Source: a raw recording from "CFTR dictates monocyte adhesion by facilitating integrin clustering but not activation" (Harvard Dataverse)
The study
The authors examine how the chloride channel CFTR, mutated in cystic fibrosis, relates to monocyte adhesion and to the integrins that mediate it. The paper describes a chamber coated with P-selectin and ICAM-1.

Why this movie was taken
It is one of many fields recorded on three days, with or without the chemokine CCL2 and with 0, 10 or 50 µM CFTR inhibitor, to compare conditions. Here: 50 µM inhibitor (compound and timing not recorded), no CCL2 (inferred from the folder label). 'Adherence' names the assay, not the behaviour of each cell. Monocyte source is not recorded for this assay. Single panel, transmitted light with DIC-like relief; no fluorescence, and integrins are not labelled. Dark bands at top and bottom appear to be channel walls. Flow runs right to left (inferred); shear stress and time since perfusion began are unknown. 512 x 512 px, about 0.97 µm per pixel (inferred); 30 frames, 0.1 s apart (inferred), 0 to 2.9 s. All raw frames, fixed contrast, no registration. The short clip limits what slow movement can be seen, and cell density differs between fields. It was not chosen for what it shows and may be uneventful.

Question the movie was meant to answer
How do monocytes given CFTR inhibitor without CCL2 behave on the coated surface under flow?

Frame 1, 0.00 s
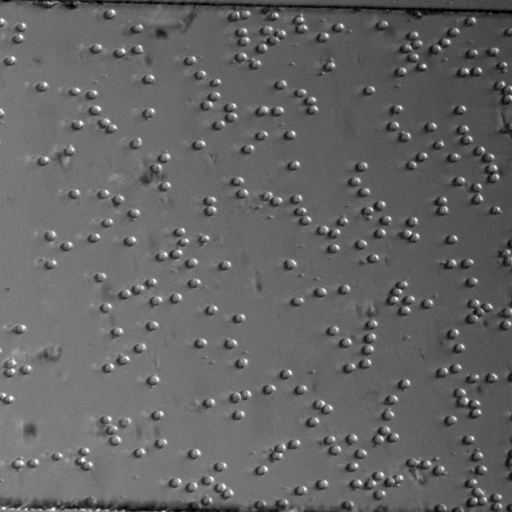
Monocytes in this chamber face a reconstituted fragment of inflamed vessel wall, coated with P-selectin and ICAM-1. In other leukocyte work, PSGL-1 on the cell forms quick, force-bearing bonds with P-selectin that catch and roll the cell, and firm arrest needs β2 integrins such as LFA-1 to extend and bind ICAM-1. Chemokine normally drives that switch, CCL2 acting through CCR2, but none is supplied here; PSGL-1 engagement alone can also extend β2 integrins, as shown in neutrophils on P-selectin (PMC9692129). The cells have instead received 50 µM CFTR inhibitor, so the test is whether impairing this chloride channel alters attachment without the chemokine cue. This field alone cannot separate a drug effect from baseline adhesion.

At this moment about 270 monocytes lie at or very near the coated surface, nearly all in one focal plane. Nearly all are round, roughly 10 µm across, with no obvious flattening, lamellipodium or uropod, so they have not visibly spread or polarized; one oval body in a small cluster near the lower wall may be a deformed cell or two overlapping ones. Many sit in pairs, short strings and small groups, but close neighbours are no more common than chance landing at this density would give, so the pattern does not show that bound cells captured others. Beside the upper wall one faint smear is probably an unbound cell sweeping past. A still frame cannot distinguish rolling on P-selectin from integrin-mediated arrest, or either from loose settling; displacement along the flow will begin to separate them.

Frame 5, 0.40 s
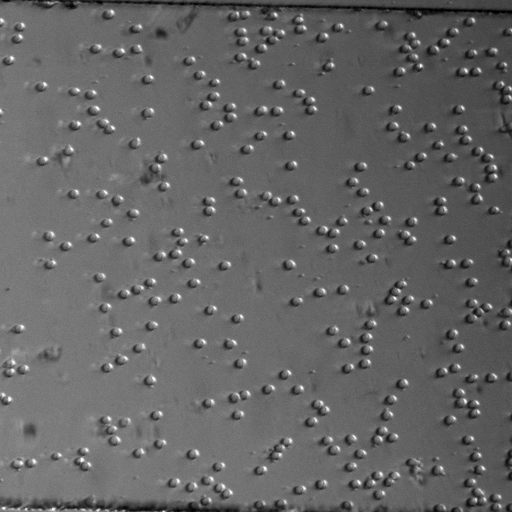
Most monocytes are creeping downstream while still held at the surface, which fits slow rolling on P-selectin better than uniform firm arrest. Fixed specks stay in place while the typical cell shifts about 0.8 µm with the flow, roughly 2 µm/s. An unbound cell beside the upper wall crosses about 120 µm in 0.1 s, so creeping cells move several hundred times slower than free ones and must be held by bonds. A few move several times farther than the rest and some show no measurable shift. In selectin systems, this spread comes from PSGL-1 bonds breaking at the rear as new ones form at the front, so each cell's pace depends on its bond number. Stationary cells could have engaged ICAM-1 through integrins, or simply be between steps.

One monocyte blurs and jumps about 6 µm downstream in the first 0.2 s, then drops back to the common creep beside a short string of cells; bond loss followed by recapture is likely, helped perhaps by its neighbours. Near the lower wall, a cell in a pair fades at 0.3 s and by 0.4 s sits about 10 µm downstream and slightly to the side, against a patch of debris. It therefore let go and was caught again, perhaps by the debris, and did not leave the surface for good. So without CCL2, attachment is widespread but loose; the inhibitor's contribution cannot be judged from this field.

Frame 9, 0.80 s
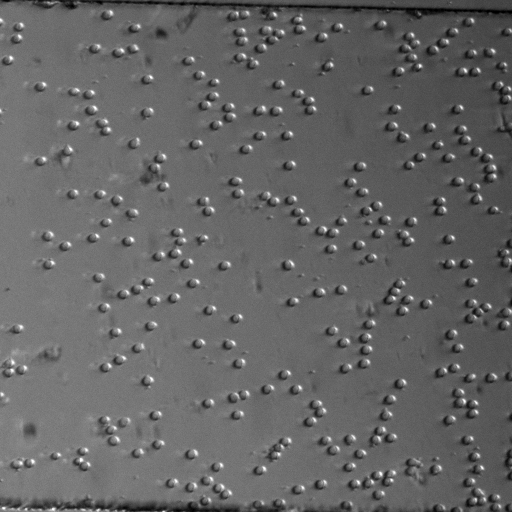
The monocytes keep rolling slowly without settling into firm arrest. Most advance another 0.8 µm or so downstream, the same 2 µm/s as before, while surface specks stay put. Unbound cells show what the bonds are resisting: at 0.8 s two sweep into the upper part of the field as streaks more than 100 µm long, a near thousandfold difference in speed. The clearest step among bound cells comes from a touching pair near mid-field. One cell barely moves until 0.6 s, then blurs and slips, ending about 5 µm downstream, while its partner advances only about 1 µm. Cells in nearly the same flow can therefore differ sharply in pace, which points to local bond number rather than uniform drift. Probably a few load-bearing PSGL-1/P-selectin bonds broke at the rear before new ones slowed the cell; in neutrophils on P-selectin, breaking a single membrane tether gives just such a forward microjump (PMC4928115).

Another monocyte downstream of a loose row covers about 4 µm more gradually, and one at the downstream edge blurs as it shifts out of the field. The cell caught against debris near the lower wall stays there, edging forward about 4 µm. A few cells show no resolvable movement; integrin binding to ICAM-1 is possible, but so is a pause. None visibly flattens or polarizes, so loose attachment still predominates.

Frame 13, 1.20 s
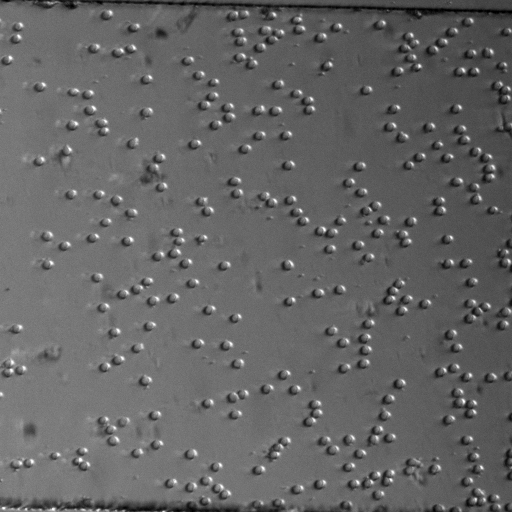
The monocyte population keeps creeping downstream at the same slow pace, most cells gaining about 0.7 µm against fixed surface debris, so the layer is not moving toward arrest. Three unbound cells cross at 0.9 to 1.0 s, two in the upper part and one near mid-field, at roughly 3 mm/s, and none is captured on the way. One bound cell is a sustained fast roller: in a tight trio in the lower half, the middle cell gains about 4 µm here after about 6 µm since the start, and draws level with one partner while both move only about 1 µm. It has not been caught and held; it probably carries fewer load-bearing PSGL-1 bonds than its neighbours, or forms them more slowly. Another cell toward the upstream side gains about 3 µm, most of it by 1.0 s, then eases, as if replacement bonds had taken up the load.

A few round monocytes, including isolated ones, show no measurable shift. They could be integrin-held on ICAM-1 or simply paused. Some turning is visible where a cell carries a marker: a particle on one monocyte's flank has advanced about 5 µm since the start while the cell advanced about 3 µm, as expected on the moving surface of a rolling cell. For unmarked cells, "rolling" remains an inference from speed, since creeping on stretched tethers would look similar.

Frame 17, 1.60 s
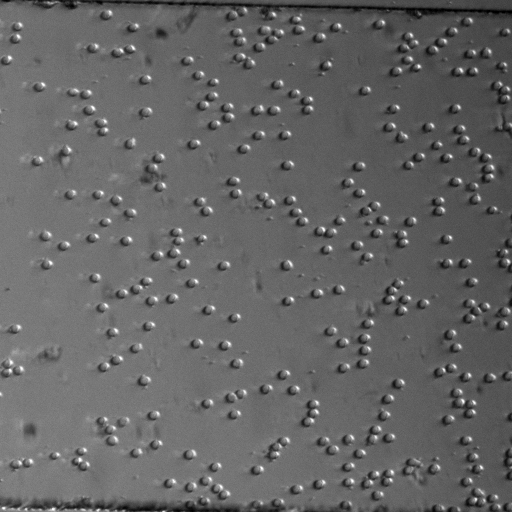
The monocytes are still in slow, individually paced creep, with no shift toward general arrest: most gain another 0.9 µm or so downstream while surface specks hold still. The fastest cells again stand out. Near the lower wall one slips about 5 µm, most of it between 1.2 and 1.4 s, and a cell in a cluster near the upper wall gains about 3.5 µm with a short jump at 1.4 s. In a touching pair toward the upstream side one cell gains about 3 µm, slowing as it comes level with its partner, which moves about 1 µm. The fast roller in the lower-half trio likewise gains another 3 µm, slowing only at the end, once it lies alongside its partners. Shelter from the flow or contact with the neighbour could brake both, but chance bond formation could too.

An isolated monocyte toward the downstream side gains less than 1 µm by 1.4 s, then about 2 µm more by 1.6 s, mostly in one 0.1 s step. A slip therefore needs no neighbour contact, which supports turnover of that cell's own bonds, probably PSGL-1 with P-selectin, though uneven coating could contribute.

Several cells, including one near the upper wall, still show no measurable shift over 0.4 s. β2 integrin–ICAM-1 bonds could hold them, but so could well-loaded selectin bonds. I see no clear detachment or spreading, so attachment persists without demonstrating integrin activation or a drug effect.

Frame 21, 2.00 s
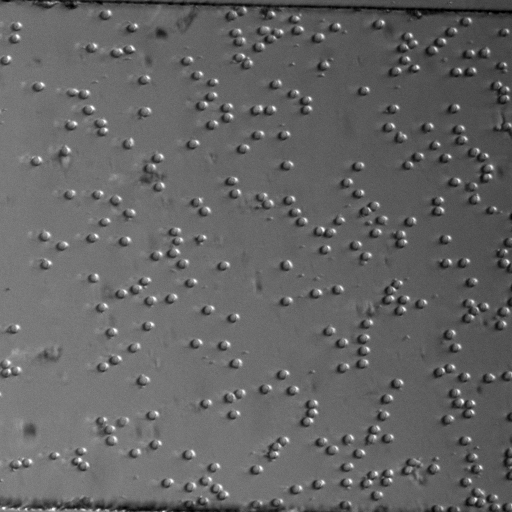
The monocytes continue to creep downstream while held, again mostly about 1 µm in 0.4 s, so neither general arrest nor release is developing. What differs is how the faster cells move. Near mid-field in the upper half, one cell advances about 4 µm in small, fairly even increments, closing on a downstream neighbour that barely moves. In a small cluster near the upper wall, another gains about 3 µm, also gradually. Neither shows an abrupt blur-and-catch slip, so not every fast advance needs sudden loss of most attachments. A faster bond turnover, probably PSGL-1 on P-selectin, would give this smoother motion; stretching membrane tethers or deforming microvilli could too, and neither is resolved here.

A few monocytes still hold position within measurement limits, yet remain round. Integrin–ICAM-1 binding and many simultaneous selectin bonds both remain possible. I see no clear detachment, and the inhibitor's contribution still requires comparison with untreated fields.

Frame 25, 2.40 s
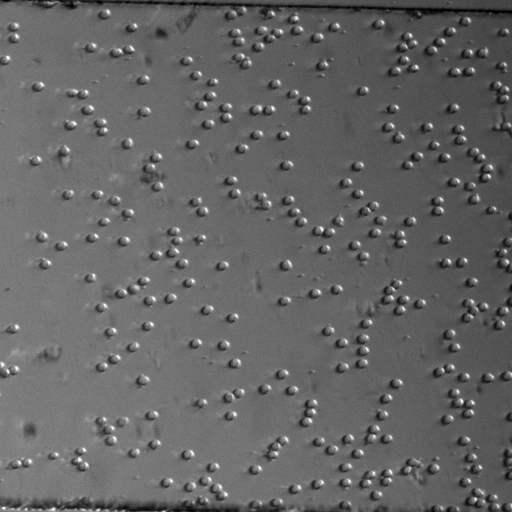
The monocytes remain in slow, bond-limited creep: most gain roughly 0.8 µm downstream, without a shift toward arrest or release. Two more unbound cells streak through without being captured, so free flow continues above the bound layer. The faster bound cells again show both kinds of advance. An isolated monocyte in the lower half gains under 1 µm by 2.1 s, then moves nearly 4 µm more, and slows slightly by 2.4 s. In the upper half another gains about 3.5 µm in almost equal steps, while one toward the downstream side makes over half of its 3 µm in a single 0.1 s step. That supports a continuum of bond turnover, probably PSGL-1 on P-selectin, rather than separate rolling and slipping populations.

In a touching trio at the downstream edge, one cell slips about 5 to 6 µm past a partner that advances only about 1 µm, more than half of it by 2.1 s, so contact does not lock neighbours to a common pace. The middle cell of an oblique three-cell string starts to shift at 2.3 s and blurs as it gains about 2 µm more at 2.4 s, perhaps the start of a slip.

A few round cells still show no measurable movement, but integrin–ICAM-1 arrest remains unproven, as does any inhibitor effect.

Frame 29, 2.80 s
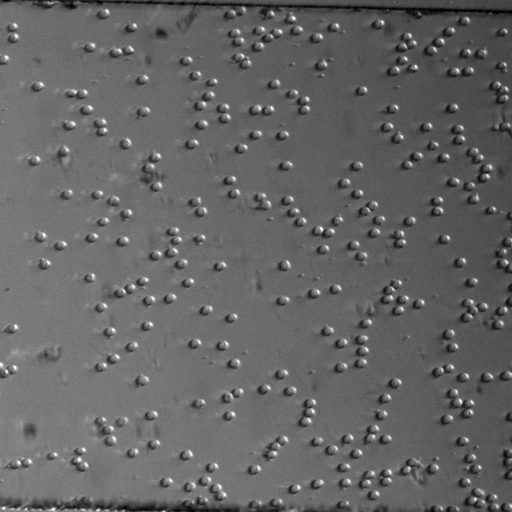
Slow bond-limited creep still dominates, about 0.8 µm downstream for most monocytes, but one cell now loses its hold altogether. In a side-by-side pair toward the upstream side, the downstream cell creeps with the rest until 2.6 s. At 2.7 s only a pale ghost with a short downstream smear remains, because the cell leaves during that exposure, and at 2.8 s it is a streak about 200 µm long heading downstream, not recaptured nearby; its partner stays attached and advances about 2 µm. The change from micrometres to millimetres per second within a tenth of a second fits failure of its last load-bearing bonds, probably PSGL-1 on P-selectin, before replacements formed. A cell that was already unbound passes just before, at 2.6 to 2.7 s, at similar speed.

Another monocyte, in the upper half, slips about 5 µm between 2.4 and 2.6 s, but has nearly stopped by 2.7 s with no neighbour touching it, so the surface itself can recapture a cell. The middle cell of the oblique string completes the slip suspected at 2.4 s, moving about 3 µm and slowing.

Slip and release may therefore be two outcomes of the same bond failure. Apparently stationary cells remain round; neither integrin-mediated arrest nor a drug effect is established.

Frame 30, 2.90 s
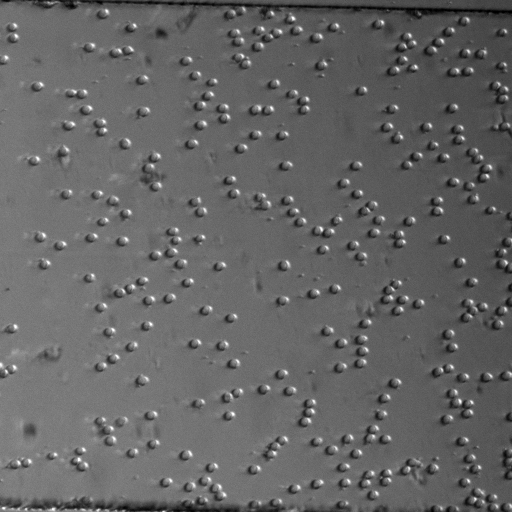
The monocytes still at the surface stay bound through this last 0.1 s, with no clear slip, new release or capture, while the cell just released is carried on downstream at over 2 mm/s without rebinding. At the earlier 2 µm/s, a bound cell would advance only about 0.2 µm, less than a pixel, so apparent stillness is not evidence of arrest. It also fits the pattern so far: abrupt bond failures are brief and affect few cells at once, while most remain held, probably by turning over PSGL-1/P-selectin bonds.

Over the whole clip, then, inhibitor-treated monocytes without CCL2 stay round and mostly creep slowly, with occasional slips and a single clear loss among about 270 cells. Roughly a third pause for some 0.4 s stretch, yet no more than about 2% hold position throughout, so most stationary moments are pauses, not arrest. On the few cells that carry a visible particle, it swings round as the cell advances, which supports true rolling. The rare fixed cells could be held by β2 integrins on ICAM-1 or by many selectin bonds; 2.9 s is too short to decide, or to exclude later spreading. Whether CFTR inhibition shaped this behaviour needs untreated and CCL2 fields, ideally with integrin blockade.

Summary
Monocytes in this chamber hold onto P-selectin and ICAM-1 against flow. From other leukocyte work, PSGL-1 probably forms short-lived bonds with P-selectin, and firm arrest would need activated β2 integrins on ICAM-1. From 0 to 2.9 s most cells creep downstream at about 2 µm/s, gaining roughly 5 to 8 µm while surface debris stays fixed. Unbound cells cross the same field as streaks at about 1 to 3 mm/s, so the creep is about a thousandfold slower than free flow and must be bond-limited. The pace does not fall, so the population does not progress to arrest. Individual cells slip 4 to 6 µm and are caught again, for example at 0 to 0.2, 0.6 to 0.8, 1.2 to 1.4 and 2.4 to 2.6 s; others advance fast but steadily. One cell lets go near the lower wall and is caught about 10 µm downstream against debris by 0.4 s. Only one is clearly lost: it releases between 2.6 and 2.7 s and is swept away. About a third of cells pause for some 0.4 s stretch, but no more than about 2% hold position throughout. Nearly all cells remain round, with no resolved spreading or polarization, and particles on a few cells swing round as they advance, which supports rolling.

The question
Partly. The movie shows clearly how these cells behave: with inhibitor and no CCL2, most stay attached but creep, slip occasionally, rarely detach, and do not visibly spread. Comparing 0.00 with 2.90 s shows the general creep and the few cells that hold position; 0.60 to 0.80 and 2.40 to 2.60 s show slips; 2.60 to 2.80 s shows a loss. The movie alone does not show whether CFTR inhibition causes any of this. Two same-day fields with neither inhibitor nor CCL2 creep at about the same median speed (1.9 and 2.2 µm/s) with about 1% of cells fixed, so no inhibitor effect is evident without CCL2. Fields differ, though: another 50 µM field has about 15% of tracked objects fixed, including broad, flattened cells, and a field with CCL2 and 10 µM inhibitor has about 23%. Those fields show what spreading looks like here, and that this field lacks it. Related work reports that CFTR-deficient monocytes cluster integrins poorly but activate them normally (PMC13685610), a defect in chemokine-driven adhesion that a field without CCL2 may not reveal. Shear and perfusion time are unknown, and neither integrin state nor chloride transport is measured. Widespread attachment is not the same as integrin-mediated arrest.

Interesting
1. An isolated round monocyte toward the upstream side does not move measurably in 2.9 s, while near neighbours gain 5 to 7 µm. I am confident of the difference, not its cause: β2 integrin binding, many selectin bonds or a sticky patch of coating. Longer recording with β2 or P-selectin blockade, and P-selectin-only chambers, would separate these.

2. Slipping cells, including isolated ones, are recaptured within a few tenths of a second, whereas the lost cell reaches over 2 mm/s and does not rebind in view. Slips probably reflect loss and replacement of a few load-bearing bonds, moderately sure; in neutrophils on P-selectin, breaking one tether gives such a forward microjump (PMC4928115). Uneven coating could contribute. Faster imaging with labelled membrane, at varied P-selectin density and shear, would test it.

3. Touching monocytes slide past one another: in a mid-field pair, one advances about 14 µm while its partner gains about 9 µm. I am fairly sure that contact does not fix a common pace. Two fast cells, one in a trio and one in a pair, slow once level with a neighbour; shelter from flow is a guess. No capture by neighbours is seen, and close pairs are no commoner than chance. L-selectin or PSGL-1 blockade and lower cell density, with capture events recorded, could test that.

